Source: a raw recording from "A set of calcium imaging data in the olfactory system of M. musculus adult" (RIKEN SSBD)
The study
In vivo two-photon GCaMP imaging (Olympus FV1000) of the adult mouse olfactory system, from sensory neurons to mitral/tufted cells. The collection was made to compare activity during nasal airflow (natural breathing, artificial sniffing or continuous flow) and during odors at several dilutions.

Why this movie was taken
It is one odor trial of many, cineol 1:100 (dilution inferred from the file name), in a living tracheotomized mouse. GCaMP3 reports calcium in mitral/tufted cells, inferred to be their dendrites in glomeruli. Artificial sniffing, one cycle per 0.6 s (inferred). Odor times are not recorded; onset near 55 s is inferred from other sampled trials of the series. Both panels show the same 509 x 509 µm field, 1.99 µm per pixel. Left: fluorescence in gray, fixed contrast. Right: dF/F against the mean of 48-53 s; black no change, red to yellow to white increase, blue to cyan decrease. 88 frames, 0.429 s apart, 39.9 to 77.3 s of an 81 s recording, 3-frame running mean. No motion or bleaching correction; detector offset not subtracted. Sniffs cannot be resolved; fast flicker or banding may be aliasing.

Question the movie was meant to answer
Does mitral/tufted cell calcium signal change during the cineol trial, and if so where, when and in which direction?

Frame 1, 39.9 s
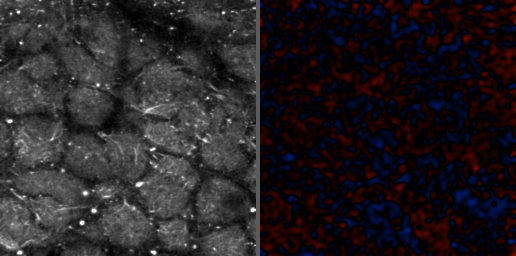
The field shows the glomerular layer of the olfactory bulb, where each rounded patch of neuropil, roughly 60 to 110 µm across, is probably one glomerulus. Sensory neurons expressing the same odorant receptor send their axons into one glomerulus and release glutamate onto the apical dendritic tufts of its mitral and tufted cells. Those tufts are the likely source of the GCaMP3 signal. Their fine branches blend into an even glow, while the bright strands crossing some patches are probably thicker dendrites. The dim seams between glomeruli fit unlabelled juxtaglomerular cells, glia and vessels.

Because each glomerulus draws on one receptor type, cineol should drive only some of them. Local interneurons, known from other work to inhibit mitral/tufted cells, could push others below their resting level. Artificial sniffing keeps airflow steady, so the trial asks what odor adds to airflow-driven activity.

About 15 s before the inferred odor onset, the mitral/tufted cells are at rest: calcium differs from the reference period only by weak, mottled rises and falls that mostly ignore glomerular borders. A few glomerulus-sized patches in the lower part of the field sit slightly below reference, perhaps from spontaneous or sniff-locked fluctuation, so small changes later will need to outlast this background.

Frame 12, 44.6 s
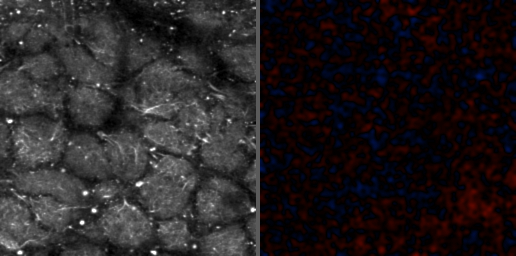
Before the inferred odor onset, mitral/tufted calcium in a few lower glomeruli is already fluctuating one glomerulus at a time. The glomerulus at the lower edge, with a thick dendrite entering its top, was below reference at 39.9 s, slightly raised at 40.8 s, low again at 42.5 s and clearly raised at 43.8 s. By 44.6 s it is back near reference. The rise fills the rounded neuropil up to the dendrite's entry, so the tuft probably changes together, as expected if its cells share sensory input and are coupled.

The larger glomerulus to its right, low at 39.9 s, is weakly raised at 44.6 s, when its neighbor has settled. This mismatch argues against a field-wide brightness shift, though local tissue movement could still contribute. Airflow-driven bursts are a plausible cause, but the apparent rhythm may be aliased from sniffing. The earlier low patches were therefore moments in an ongoing fluctuation, and an odor response here must be larger or more sustained.

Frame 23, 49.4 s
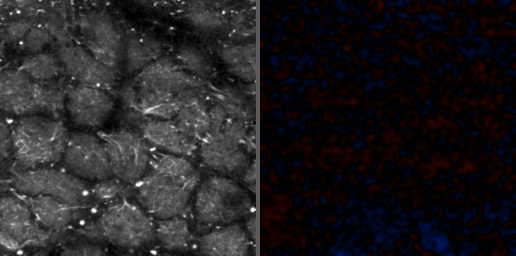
Before the inferred odor onset, mitral/tufted dendrites of one glomerulus hold raised calcium for several seconds. The glomerulus near the lower right, already weakly raised at 44.6 s, stays up until 48.1 s, with crests near 45.1, 46.8 and 48.1 s, then drops by 48.5 s and is near reference at 49.4 s. The small glomerulus beside it joins only the first crest, at 45.1 s. Most neighbors stay flat and the anatomy holds still, so bulk tissue movement is an unlikely cause. The crests lie about 1.5 s apart, the interval expected when a 0.6 s sniff is undersampled at this frame rate, so they may be aliased sniff-locked bursts riding on a slower rise in drive or excitability. In other work, mitral cells sharing a glomerulus fire together, and gap junctions between their tufts can synchronize them in models (PMC3459005), a plausible way to move a whole tuft.

Other glomeruli fluctuate out of step: the elongated one at lower left is weakly raised at 48.5 s, and the small one near the lower edge dips at 47.6 and 49.4 s. Inhibition or a lull in drive could explain the dips. Because spontaneous swings can last about 4 s, a brief post-odor rise alone would be weak evidence.

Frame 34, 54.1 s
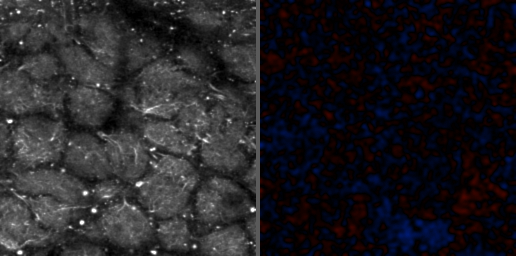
Still before the inferred odor onset, mitral/tufted dendrites of two neighboring glomeruli at the lower edge swing up and down almost together. The small glomerulus is below reference at 49.4 and 50.2 s, clearly raised at 51.1 s and near reference by 51.9 s. Its larger neighbor, the one with the thick entering dendrite, also rises by 51.1 s but stays weakly raised at 51.9 s. Both are low at 53.2 and 54.1 s. Their different decay argues against a single brightness artifact. Shared sniff-driven input or interneurons linking glomeruli could align them, though aliased sniffing may shape the timing.

The glomerulus near the lower right dips weakly at 50.2 s and is weakly raised at 54.1 s, while most glomeruli show only mottled fluctuation. These late dips precede the inferred onset, so they cannot be read as odor inhibition. Part of their depth may also reflect rises inside the reference window.

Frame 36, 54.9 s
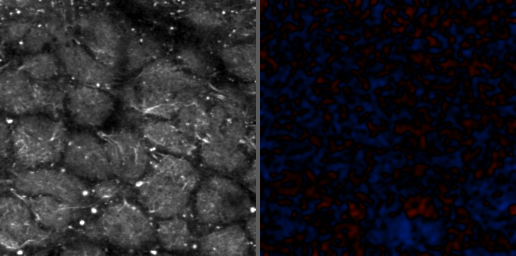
As the inferred odor onset arrives, mitral/tufted dendrites still show only weak local swings. The glomerulus near the lower right loses its weak calcium rise by 54.9 s and dips slightly over part of its neuropil. The two neighbors at the lower edge stay low, though the small one's dip is shallower. Their low state has now lasted about 1.7 s and began before the odor was due, so a lull in drive or ongoing inhibition is likelier than an odor effect.

The newest change is in the lower end of the large oval glomerulus just above them, where a faint rise strengthens between 54.1 and 54.9 s while the rest of its neuropil stays near reference. This could be local input to one group of tufts, or a small separate glomerulus lying against it. It is no stronger than earlier spontaneous rises, and frame averaging blurs its timing around onset, so it cannot yet be called a cineol response. It would need to grow or persist.

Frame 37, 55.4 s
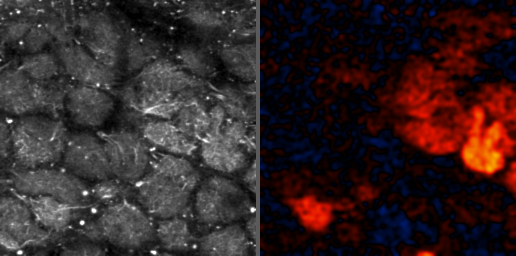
Cineol has probably reached the nose: mitral/tufted dendrites of a select group of glomeruli raise their calcium almost together, within one frame step and far above any earlier spontaneous swing. The strongest rise fills a glomerulus on the right side and runs into two finger-like extensions, perhaps tuft lobes or dendrite bundles. The large glomerulus up and to its left and the strand-rich one between them respond more moderately, the strand-rich one slightly ahead. A small glomerulus at lower left, where long dendrites converge, and patches at the right and lower edges also rise.

Many neighbors stay near reference, and the anatomy holds still, which argues against movement. The graded, patchy pattern fits receptors with different cineol sensitivity driving glutamate release onto these tufts. The rise looks fainter toward the top of the field, where only a diffuse signal shows. If each frame is scanned from the top down, those rows were recorded earlier, perhaps before the odor arrived, so their weakness need not mean slower glomeruli. Frame averaging also blurs the exact onset.

The local rise noted at 54.9 s has not grown, so it was probably spontaneous. No clear new inhibition appears; the low patch near the lower edge predates the odor.

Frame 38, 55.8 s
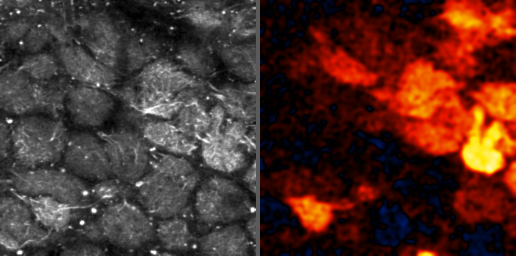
Mitral/tufted dendrites are still loading calcium, so the cineol response is growing in both strength and breadth. The strongest glomerulus, with its two extensions, climbs further, while its upper-left neighbor overtakes the strand-rich one beneath it, reversing the order at 55.4 s. Different receptor sensitivity, or different local inhibition, could set these rates, though the running mean stretches an abrupt rise over neighboring frames.

An elongated glomerulus in the upper middle and neuropil at the upper right now rise clearly. The diffuse rise noted there at 55.4 s was therefore partly the start of a strong response. These upper tufts need not have started later: in a top-down scan they are sampled a fraction of a frame before the glomeruli below. The glomerulus near the lower right, scanned later than most, also begins to rise faintly, so its weakness here probably does reflect a slower or weaker response. At lower left, the rise follows a long dendrite from the active glomerulus toward a small patch, so calcium is probably elevated along the process as well as in the tuft.

Much of the lower and left field stays near reference. The lower-right corner glomerulus dips weakly, possibly lateral inhibition, but no deeper than spontaneous dips.

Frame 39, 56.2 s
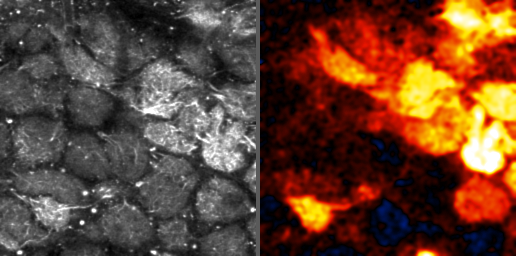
Mitral/tufted dendrites in the responding glomeruli keep accumulating calcium, and the steepest gains are now in the right and upper field. The strongest glomerulus reaches the top of the display range, so further growth there may be hidden. Its upper-left neighbor still outpaces the strand-rich one beneath it, with a sharp border between them, as expected if each follows its own receptor input. The lower-left glomerulus gains less, perhaps nearing a plateau. Continued odor input over successive sniffs probably drives the climb, though slow GCaMP3 kinetics and frame averaging also smooth it.

The glomerulus near the lower right, which swung spontaneously before odor and was faintly raised at 55.8 s, now climbs steeply throughout its rounded neuropil, about one frame behind its neighbors. Weaker receptor sensitivity or slower network recruitment could delay it.

The glomerulus with the thick entering dendrite is now more evenly below reference. Because its dip began before odor, cineol may be deepening it through lateral inhibition, but this is unproven.

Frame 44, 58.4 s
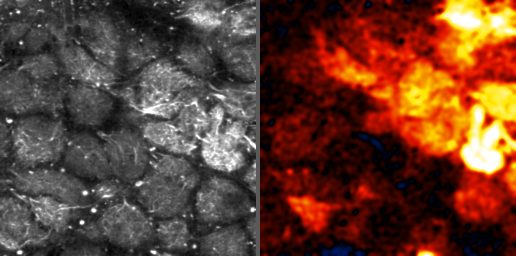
Mitral/tufted dendrites pass their peak and begin losing calcium, at very different rates. The lower-left glomerulus peaks first, near 56.2 s, and loses about half its rise by 58.4 s. The elongated upper-middle glomerulus and the large one beside it peak near 56.7 s and fade steadily, the large one until it nearly matches the strand-rich one beneath. The late-starting lower-right glomerulus peaks near 56.7 to 57.1 s, so its later start did not bring a later peak, and it then fades quickly. The strongest glomerulus and upper-right neuropil stay at or near the ceiling of the change map, but their fluorescence also peaks near 57.1 s and has lost roughly 15% of its rise by 58.4 s.

Receptor adaptation in sensory neurons, or interneuron feedback that limits glutamate release, could cause the fading. Falling odor concentration is also possible, since its offset is unknown.

The strand-bearing glomerulus at far left rises weakly from about 56.7 s, perhaps through a low-sensitivity receptor, and is still holding. The glomerulus with the thick entering dendrite returns to near reference while its neighbors are still active, which weakens the suggestion that cineol was deepening its dip.

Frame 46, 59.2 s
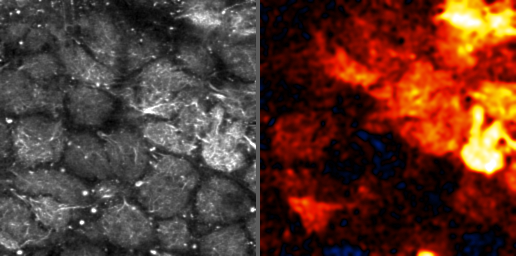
Mitral/tufted dendrites in most responding glomeruli are now losing calcium, but each at its own pace. The strongest glomerulus and its finger-like extensions drop below the display ceiling over most of their neuropil by 59.2 s, continuing a decline that began soon after 57 s. The large glomerulus to its upper left and the strand-rich one beneath fade faster in proportion. The late-starting lower-right glomerulus falls fastest relative to its peak, ending only weakly raised, as if its drive has nearly stopped.

The lower-left glomerulus also keeps declining, and the upper-right neuropil loses the least of the strong responders. In contrast, the far-left glomerulus holds or slightly gains. Falling odor alone would need receptor-specific thresholds to explain this spread; adaptation or local inhibition may add to it. In other work, adapting and sustained patterns are already present in the glutamate reaching these tufts (PMC8059884), so different sensory drive is a plausible source.

The central glomerulus with curved dendrites stays near its resting calcium on average. Only a narrow strip along one thick dendrite is slightly low, as it has been since about 55.4 s; reduced local drive or a very slight strand shift could explain it.

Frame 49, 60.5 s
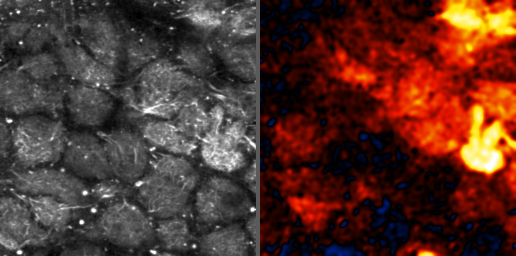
Mitral/tufted dendrites keep losing calcium gradually, and the response is contracting toward its strongest glomeruli. The elongated upper-middle glomerulus, its large neighbor and the strand-rich one beneath all dim, keeping their outlines and brightest cores, as if drive or calcium is waning across each tuft. The lower-left glomerulus continues the decline it began soon after its early peak. The neuropil just above the strongest glomerulus falls quickly, while the finger-bearing glomerulus itself stays near the display ceiling. So the two probably belong to different inputs, with stronger or less adapting drive to the latter. The late-starting lower-right glomerulus has levelled off weakly raised, so its drive has not fully stopped.

The glomerulus with the thick entering dendrite dips again, weakly and mostly in its right half at 60.5 s. Lateral inhibition could do this, but the dip resembles its pre-odor swings. The central glomerulus with curved dendrites stays near reference, so the movie gives no sign of sustained inhibition there.

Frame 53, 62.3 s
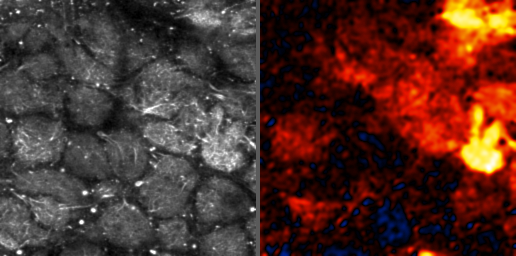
Mitral/tufted dendrites continue a slow loss of calcium about 7 s after the inferred onset, with no new glomeruli joining. The large glomerulus and the strand-rich one beneath fade together, the latter keeping slightly more signal, and the elongated upper-middle and lower-left glomeruli weaken too. The finger-bearing glomerulus loses only a little from its brightest core, and the upper-right neuropil barely changes. Such persistence suggests continuing drive, perhaps because cineol remains in the nose or clears slowly from their receptors; GCaMP3 decay alone would probably be faster. The far-left glomerulus also holds its weak rise, so persistence does not simply follow response strength.

The right half of the glomerulus with the thick entering dendrite stays below reference throughout, a steadier dip than its earlier flicker. Local inhibition of some tufts is possible, but its pre-odor dip was similarly long. In the central glomerulus, the narrow strip along a thick dendrite remains slightly low while the surrounding tuft sits near reference, so any inhibition there would be very local.

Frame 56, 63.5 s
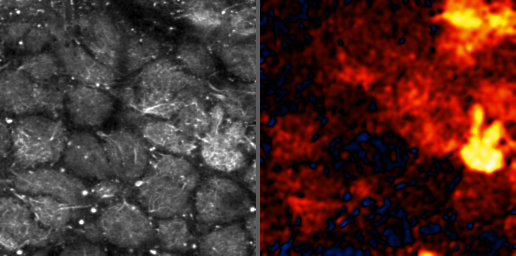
Mitral/tufted dendrites of the cineol-responsive glomeruli keep slowly losing calcium, while the strongest ones hold most of theirs. From 62.3 to 63.5 s the large glomerulus, the strand-rich one beneath and the upper-middle one each dim further, and the neuropil above the finger-bearing glomerulus fades. The finger-bearing glomerulus barely changes, so its drive probably persists. Fading in some tufts beside persistence in others fits unequal receptor adaptation or local feedback better than a simple fall in odor.

The two adjoining central glomeruli, the one with curved dendrites and its left neighbor, stand out as a dark, flecked island inside this active field. Their average calcium is within about 1% of rest, no further than it wandered before odor, so they are unresponsive rather than clearly inhibited. Lateral inhibition may still act on them without showing as a drop in dendritic calcium.

The far-left glomerulus eases slightly but keeps most of its weak rise. The dip beside the thick entering dendrite returns to near reference, so that low state was not stable.

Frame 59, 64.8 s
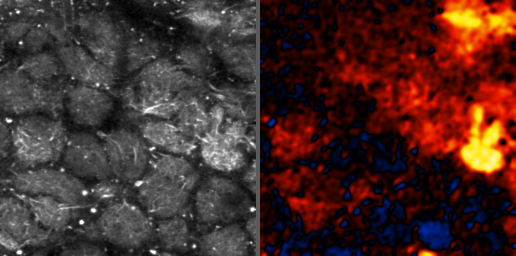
Mitral/tufted dendrites of the small glomerulus near the lower edge drop below resting calcium, while its upper-right neighbor ends its cineol response. The small glomerulus goes from near reference at 63.5 s to a nearly uniform dip of about 10% that fills its outline by 64.8 s. Such a fast, confined fall argues against bleaching there. Lateral inhibition or a lull in sensory drive could cause it, but this glomerulus also dipped before odor. The glomerulus with the thick entering dendrite turns slightly low by 64.0 s and stays so, so the two again share a low period, the small one falling further.

The late-starting lower-right glomerulus loses its residual rise after 64.0 s and is near reference by 64.8 s, so its remaining drive has probably stopped or been outweighed by inhibition. The finger-bearing glomerulus dims only slightly in its core and the upper-right neuropil stays high, so drive to these probably continues. The far-left glomerulus is still weakly raised. The central pair remains at its resting level, unresponsive amid active neighbors.

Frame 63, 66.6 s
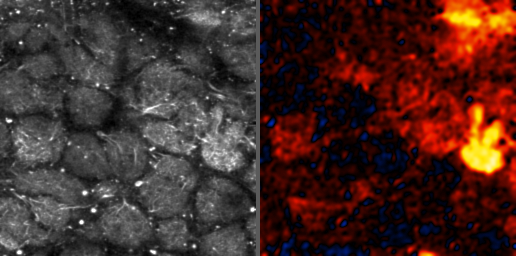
Mitral/tufted dendrites in the lower glomeruli swing back up from their low state one after another, while the strongest cineol responses persist. The late-starting lower-right glomerulus dips slightly at 65.3 s, then turns weakly positive from 65.7 s. My suggestion that its drive had stopped was therefore premature, although this rise may be a return to its pre-odor fluctuations. The small glomerulus beside it stays uniformly low through 65.7 s and recovers by 66.6 s. The glomerulus with the thick entering dendrite remains slightly low at 65.7 s before easing. This staggered rebound argues against bleaching and sustained odor inhibition; changing sensory drive or temporary interneuron inhibition fits better.

The large glomerulus and the lower-left one keep fading, but the finger-bearing glomerulus and the core of the upper-right neuropil hold nearly steady about 11 s after inferred onset, so their drive probably continues. The round glomerulus above the central pair has settled close to reference after a weak early rise; its dark flecks are too scattered to call inhibition.

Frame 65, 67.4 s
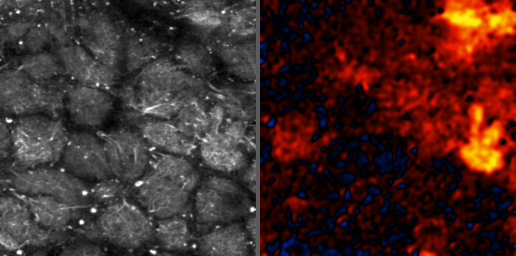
Mitral/tufted dendrites of the finger-bearing glomerulus begin to lose calcium clearly, ending a slow decline that had left it strongly active. The loss is small by 67.0 s and much larger by 67.4 s, and it runs through the main tuft and both extensions together. This supports their sharing one input. Sensory drive has probably weakened, most simply through cineol leaving the nose, though adaptation or growing local inhibition could also act.

The strand-rich glomerulus, the lower-left one and the patches at the right and lower edges fall in the same step, and the lower-left long dendrite loses its rise. The upper-right neuropil and the large glomerulus barely change. If each frame is scanned from the top down, this split is expected from one shared end of drive: lower rows are recorded later, and the same upper tufts also lagged at onset. Different receptor thresholds are therefore not needed. The far-left glomerulus holds its weak rise, so a general brightness loss is unlikely.

The lower-right glomerulus returns from weakly raised to near reference, while the small one beside it climbs slightly above it. These opposite swings resemble the pre-odor fluctuations.

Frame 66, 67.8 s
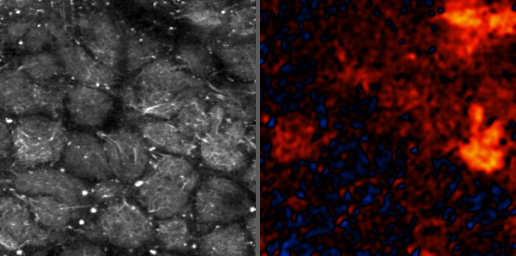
Mitral/tufted dendrites in the two most persistent responders now lose calcium together, about 12 s after the inferred onset. The finger-bearing glomerulus falls further by 67.8 s, evenly across its main tuft and both extensions, and the upper-right neuropil, still high at 67.4 s, now clearly dims too, including its lower spread. This near-simultaneous decline suggests a shared cause, most simply cineol leaving the nose, with slow GCaMP3 decay and frame averaging stretching the fall. The one-frame lag of the upper-right neuropil matches its lag at onset, as expected if the upper rows are scanned first.

The large and strand-rich glomeruli fade toward reference as well. A uniform brightness loss is unlikely, because the far-left glomerulus keeps most of its weak rise and the anatomy is essentially unchanged. The lower-right glomerulus slips just below reference in patches, a change still within its spontaneous swings. The central pair, which never responded strongly, stays near rest.

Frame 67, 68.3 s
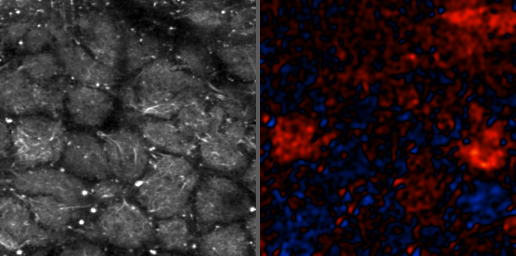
Mitral/tufted dendrites in the last strong responders are rapidly losing calcium, as expected if cineol-driven glutamate input has largely ended. The finger-bearing glomerulus drops sharply between 67.8 and 68.3 s, keeping signal mainly in its main tuft while both extensions weaken, and the upper-right neuropil falls alongside it. The large glomerulus and the neuropil between it and the finger-bearing one break into weak rises and shallow dips around reference. Cineol clearance is still the simplest shared cause; lingering inhibition could add to the dips.

The far-left glomerulus instead holds the weak rise it has kept since about 57 s and now stands out because its neighbors have faded, so a general brightness loss cannot explain the decline. Its drive may end later, through a receptor that cineol leaves slowly, or its tufts may stay depolarized longer after input stops.

The lower-right glomerulus now sinks almost uniformly within its rounded outline. Such a confined fall suggests reduced drive or local inhibition of the whole tuft, although it also dipped before odor.

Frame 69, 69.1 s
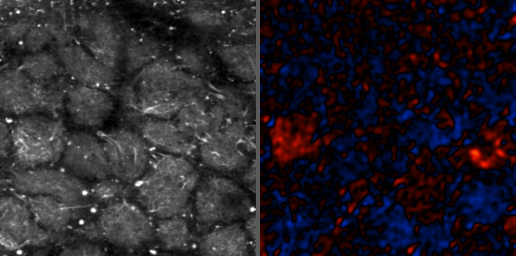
Mitral/tufted dendrites have lost nearly all of the cineol response by 69.1 s, and some neuropil undershoots its pre-odor calcium. The upper-right neuropil falls from a clear rise to near reference, mostly by 68.7 s. The finger-bearing glomerulus keeps only small bright spots near its lower strands, which could be calcium lingering in thicker dendrites or a slight strand shift. Such rapid collapse fits the end of cineol-driven input, followed by GCaMP3 decay.

The strand-rich glomerulus, which had responded to cineol, joins into a shallow dip of about 7%, while the large oval glomerulus beneath it, which did not respond clearly, stays faintly raised. Less airflow-driven input after receptor adaptation, or lingering interneuron inhibition, could cause this. Bleaching is a poor explanation, because it should lower the oval glomerulus too. The two lower-edge neighbors turn low together by 68.7 s, as they did before odor, so these dips need not be odor-related.

The far-left glomerulus still keeps most of its long-held rise but has begun to fall, behind the other responders.

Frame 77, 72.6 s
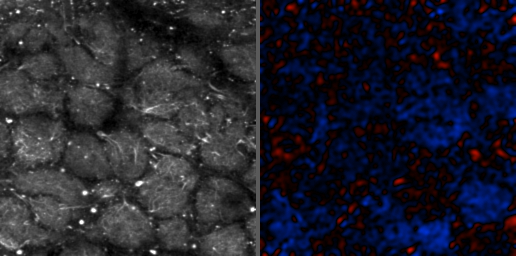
Mitral/tufted dendrites finish losing the cineol-evoked calcium, and several glomeruli now stay below their pre-odor level. The finger-bearing glomerulus barely changes to 69.6 s, loses much of its residue by 70.4 s and then fades to specks along its strands, which may be calcium lingering in thick dendrites or slight tissue shift. The large oval glomerulus fades gradually to mottled fluctuation. The far-left glomerulus drops between 69.1 and 70.4 s, ending a weak rise held since about 57 s roughly a second after the strong responders, so it was probably a slow, sustained cineol response.

The dip in the strand-rich glomerulus deepens slightly and spreads into the formerly responding neuropil above and to its right, reaching about 5 to 8%. The lower-right glomerulus and the small lower-edge one stay almost uniformly low for about 4 s, longer than their pre-odor dips. This strengthens the case for an after-effect of odor. Receptor adaptation is a good candidate, since in other work mitral/tufted habituation after prolonged odor mainly reflects reduced sensory input (PMC4585128); lingering interneuron inhibition could add to it. Bleaching is unlikely to dominate, because unresponsive neuropil at upper left and the bottom-corner glomerulus stay near reference.

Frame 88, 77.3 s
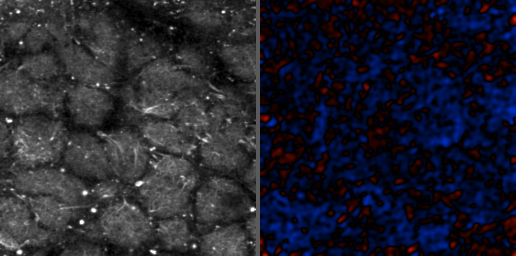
Mitral/tufted dendrites in the lower glomeruli partly recover from their low state, and no new cineol response appears. The glomerulus with the thick entering dendrite, mildly low since about 68.7 s, sinks further to about 12% below reference at 73.4 s, stays low through 74.3 s, then recovers to a shallow, patchy dip by 76.4 s. The lower-right glomerulus eases from about 75 s, halving its dip by 77.3 s. Temporary interneuron inhibition or a lull in airflow-driven input could produce such confined, reversible dips. Their recovery rules out bleaching as the main cause and weakens my case for a lasting odor after-effect there.

The dip in the strand-rich glomerulus and the neuropil to its upper right persists almost unchanged to the end, 7 to 8% below reference. Because this neuropil responded to cineol, slow recovery from receptor adaptation is plausible; unresponsive neuropil sits closer to reference, so bleaching can explain only part of it.

The residual spot in the finger-bearing glomerulus brightens again by 73.0 s, flickers until 76.4 s and largely vanishes by 77.3 s. That favors slight tissue shift over calcium lingering in thick dendrites, which should decay steadily.

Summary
Each glomerulus pools axons from sensory neurons with one odorant receptor type, and they release glutamate onto the apical tufts of mitral and tufted cells, the probable source of the GCaMP3 signal. Before the inferred odor onset (39.9-54.9 s), tuft calcium drifts weakly, sometimes across a whole glomerulus for about 4 s. At 55.4 s a select group rises far above this background, led by the finger-bearing glomerulus, and by 56.2 s it includes the upper-right neuropil and the slightly later lower-right glomerulus. Nearly all peak at 56.2-57.1 s and then fade at different rates, probably through receptor adaptation or interneuron feedback. The finger-bearing glomerulus and upper-right neuropil keep about half their peak until about 67 s, then collapse by 69.1 s, as expected if cineol leaves the nose. A weak far-left response holds from 57 s and ends about a second later than these. Some neuropil later dips below its pre-odor calcium. Dips in the lower glomeruli partly ease by 77.3 s, but those in the strand-rich responder and the neuropil above the finger-bearing glomerulus persist.

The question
The movie largely answers the question. Mitral/tufted calcium clearly rises in selected glomeruli, mainly on the right, at upper right, upper middle and lower left. Frames 55.4 to 56.2 s show the onset, 60.5 and 67.0 s the persistence, and 67.4 to 69.1 s the decline. Two other cineol trials of the series repeat the same glomeruli, onset and offset, which supports an odor response, although no blank trial was available and odor times are inferred. Decreases are much weaker. During odor the central pair stays within about 1-2% of rest, so no clear inhibition is seen there. After odor, former responders fall about 4-10% below reference. The 3-frame mean and the row-by-row scan blur latency: upper rows lag by about a frame at both onset and offset, probably because they are scanned first.

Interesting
1. Glomeruli keep different time courses: the lower-left, large and upper-middle glomeruli lose half their rise by about 59 s, the finger-bearing one only at about 67 s, and the far-left one hardly fades until odor ends. The glomerular code for cineol may therefore change over seconds. Confident of the pattern, not its cause; in other work such patterns already exist in the glutamate input (PMC8059884), so sensory-axon or glutamate imaging with measured odor timing could separate receptor adaptation from bulb processing.

2. The strand-rich glomerulus and the neuropil above the finger-bearing one, which responded, undershoot afterward, while unresponsive neuropil stays closer to reference. The undershoot recurs in the other two trials. Receptor adaptation that reduces airflow-driven input or lingering inhibition could cause it. Moderate confidence in the dip, low in its cause; blank trials, bleaching correction and GABA receptor block would test this.

3. Before odor, tufts across a single glomerulus swing together, and two lower-edge neighbors partly align. Crests in the lower-right glomerulus are about 1.5 s apart, as expected from an undersampled 0.6 s sniff, while longer swings may reflect shared input or gap-junction coupling. Moderately sure of the swings; faster imaging with airflow stopped, then coupling blocked, would exclude aliasing and test the mechanism.

